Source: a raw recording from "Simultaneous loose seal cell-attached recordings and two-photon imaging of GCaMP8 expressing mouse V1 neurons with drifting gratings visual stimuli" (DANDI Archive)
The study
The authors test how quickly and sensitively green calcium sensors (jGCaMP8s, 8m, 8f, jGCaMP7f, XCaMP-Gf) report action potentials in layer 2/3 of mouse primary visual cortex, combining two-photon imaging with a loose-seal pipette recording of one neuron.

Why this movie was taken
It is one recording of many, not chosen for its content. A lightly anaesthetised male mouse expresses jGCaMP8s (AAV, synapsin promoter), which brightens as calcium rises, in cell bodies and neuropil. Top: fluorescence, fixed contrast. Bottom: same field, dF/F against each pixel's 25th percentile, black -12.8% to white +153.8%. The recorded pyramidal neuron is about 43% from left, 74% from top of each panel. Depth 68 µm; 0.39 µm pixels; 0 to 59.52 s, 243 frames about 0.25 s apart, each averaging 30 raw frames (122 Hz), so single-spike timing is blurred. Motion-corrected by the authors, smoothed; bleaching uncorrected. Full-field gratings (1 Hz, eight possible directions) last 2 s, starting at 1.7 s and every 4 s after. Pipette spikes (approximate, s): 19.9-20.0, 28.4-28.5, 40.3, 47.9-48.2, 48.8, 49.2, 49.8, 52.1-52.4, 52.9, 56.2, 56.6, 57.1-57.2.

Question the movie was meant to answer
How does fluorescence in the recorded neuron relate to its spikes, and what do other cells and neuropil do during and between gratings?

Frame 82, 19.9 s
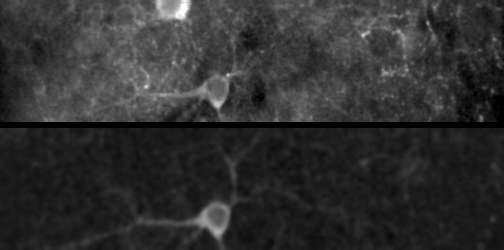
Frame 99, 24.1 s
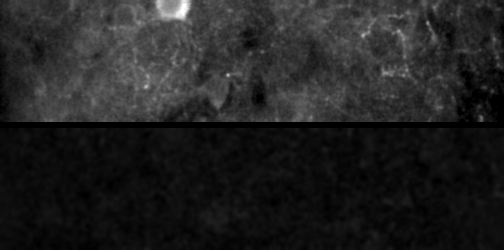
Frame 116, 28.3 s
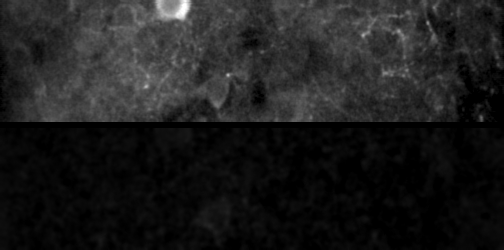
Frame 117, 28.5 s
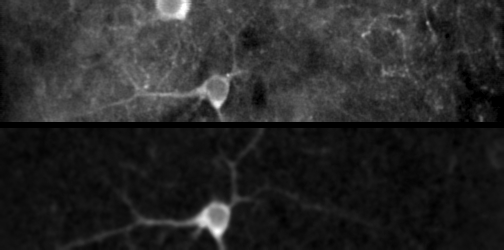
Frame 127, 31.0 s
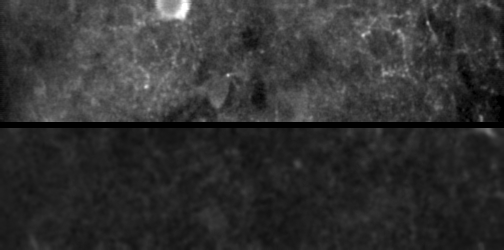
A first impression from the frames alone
All six spike bouts start just after a grating ends, mostly after gratings on the 0/180° axis. The pipette bouts begin about 0.2, 0.7, 0.6, 0.2, 0.4 and 0.5 s after grating offsets, and each has a matching calcium transient. If onsets were random in the 4 s cycle, six of six in a 0.75 s window would be rare (about 0.19 to the sixth power), although the window was chosen after seeing the data. Pooling by orientation adds to the notes: four of five 0° or 180° offsets led to firing, and only two of nine others did. This could be an orientation-selective off-response, rebound from suppression during the grating, or a response to the blank screen's luminance change.

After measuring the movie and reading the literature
Neuron fires only after gratings end
In this one-minute recording a mouse visual-cortex neuron fired all six of its bursts within three quarters of a second after moving stripes were replaced by plain grey, but eight other stripe patterns ended without firing and the tilt of the stripes was not shown to matter.

The tests that would decide the cause were not possible: repeats of each direction in this cell, changed grating durations, and membrane potential. The reader's timing test, moved unchanged to four other recorded cells, is passed by none of them (4/8, 2/12, 4/13 and 4/21 bouts; combined p = 0.25). The claim therefore covers one neuron in one minute.

In that neuron it is clear. All six bouts begin 0.15-0.75 s after a grating is replaced by grey, and 0 of 51 spikes fall in the body of a grating. Five fall at 49.8 s, 0.1 s into a grating, at the end of a bout that began before it. Calcium rises by 39-122% after those six offsets and by at most 3% after the other eight. Random timing with the same gaps gives this at p = 0.0007 to 0.005, depending on window, for a pattern noticed first and tested second. Eight of fourteen offsets evoked nothing.

The orientation part is not supported. Four of five 0/180 offsets against two of nine others is p = 0.09, or 0.19 allowing for choice of axis; the same direction sometimes fired and sometimes failed, and bouts crowd late in the clip.

One other cell (movie 123) is partly similar: 8 of 8 bouts near offsets, over six directions, but only by a wider window chosen afterwards, and p = 0.036 for phase before correction. Cells in 082 and 032 fire freely during gratings. Within the main field, two neighbours respond during gratings; a partial cell body has one large and several small events, four of seven after offsets.

Network state may decide which offsets work. Neuropil far from the cell holds or rises at bouts and sinks after seven of eight silent offsets (p = 0.002-0.006; 0.014-0.034 against late silent offsets only). But single bouts disagree, one silent offset rises too, and one of four other movies shows it. This is inference, as are release from suppression, rebound and retinal or thalamic input. Mean luminance did not change by the Methods.

Averaging blurs calcium onset by up to 0.25 s but the spikes come from the pipette, and motion is at most 0.1 px. The excerpt is about a third of the recording, so selection by chance of a favourable minute remains possible.

The passages read in the source paper do not mention offset firing. The nearest known work is PMC4537103: late, orientation-selective spikes after flashed gratings in awake mouse V1. What is left is one example after long drifting gratings under light anaesthesia, of a kind already known.

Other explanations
1. Network events that happen to fall in blanks, with no offset drive to this cell (about 25%). For: light anaesthesia, 8 of 14 offsets silent, bouts accumulate late, bouts fall where neuropil does not sink. Against: six latencies within 0.5 s; two of four other cells (082 and 032) fire freely during gratings.
2. Orientation-selective off-response, a refinement of the main explanation (about 8%). Against: p = 0.09 and 0.19, within-direction failures, time confound; cell 123 not on one axis.
3. Mean-luminance change: <5%; the blank is grey at mean luminance. Local luminance does change.
4. Chance: about 7%; p = 0.0002-0.005 by the tests above, but found post hoc and not reproduced by the frozen test in other movies.
5. Projection, averaging or excerpting: averaging 30 raw frames blurs onset by up to 0.25 s but cannot move spikes taken from the pipette trace into blanks; rounding leaves all six within 0.15-0.75 s. Excerpting is a real risk: the minute is about a third of the raw frames, and the directions shown 1-4 times each. dF/F scaling does not create the events, which are visible in the intensity panel.
6. Motion or pickup: <3%; shift at most 0.1 px. DC current was applied in a small subset of recordings; whether here is unknown.

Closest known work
Nearest: PMC4537103 (Funayama 2015, opened by passages). Awake mouse V1: grating flashes evoke early and late (>0.4 s after onset) spikes, most responsive cells being late-spiking, and late responses are orientation-selective. Same: delayed firing of V1 neurons after an oriented stimulus, seen with cell-attached recording. Differs: brief flash, awake, timed from onset. Left as new: only an example, in one cell, of bouts confined to the time after 2 s drifting gratings under light anaesthesia.
PMC2441438 (Eriksson 2008, opened by passages): upper-layer OFF responses in anaesthetised ferret areas 17/18 to a stationary square; population, latency tens of ms.
PMC5519560 (opened by passages): neuropil strongly driven by gratings and coherent in lightly anaesthetised mouse V1; offset spikes not found in the passages.
PMC11039481 and PMC7092962 opened by keyword, no match. PMC4338011 and PMC3704866: abstracts only.

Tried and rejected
Orientation: p = 0.09, 0.19. Frozen 0-0.75 s window in four other cells: combined p = 0.25; the wider window combined p = 0.009 is carried by cell 123 and was chosen post hoc. General avoidance of gratings: 2/39, 10/47, 23/54, 41/84 spikes in 123, 139, 082, 032, with p = 0.02, 0.07, 0.42, 0.57, combined 0.04: weak, not a rule. Neuropil level as predictor: none. Bout-linked neuropil rise: positive in main and 032, absent in 123, 139, 082 (p 0.13, 0.83, 0.87). My first neuropil p values (up to 0.0008) were too favourable because they re-used eight silent offsets; replaced by label exchange. Earlier statement that (451,111) is selective for 45/225 offsets is dropped: a fourth small event follows 0°. Ten title/abstract searches, so absence from print is weakly tested.

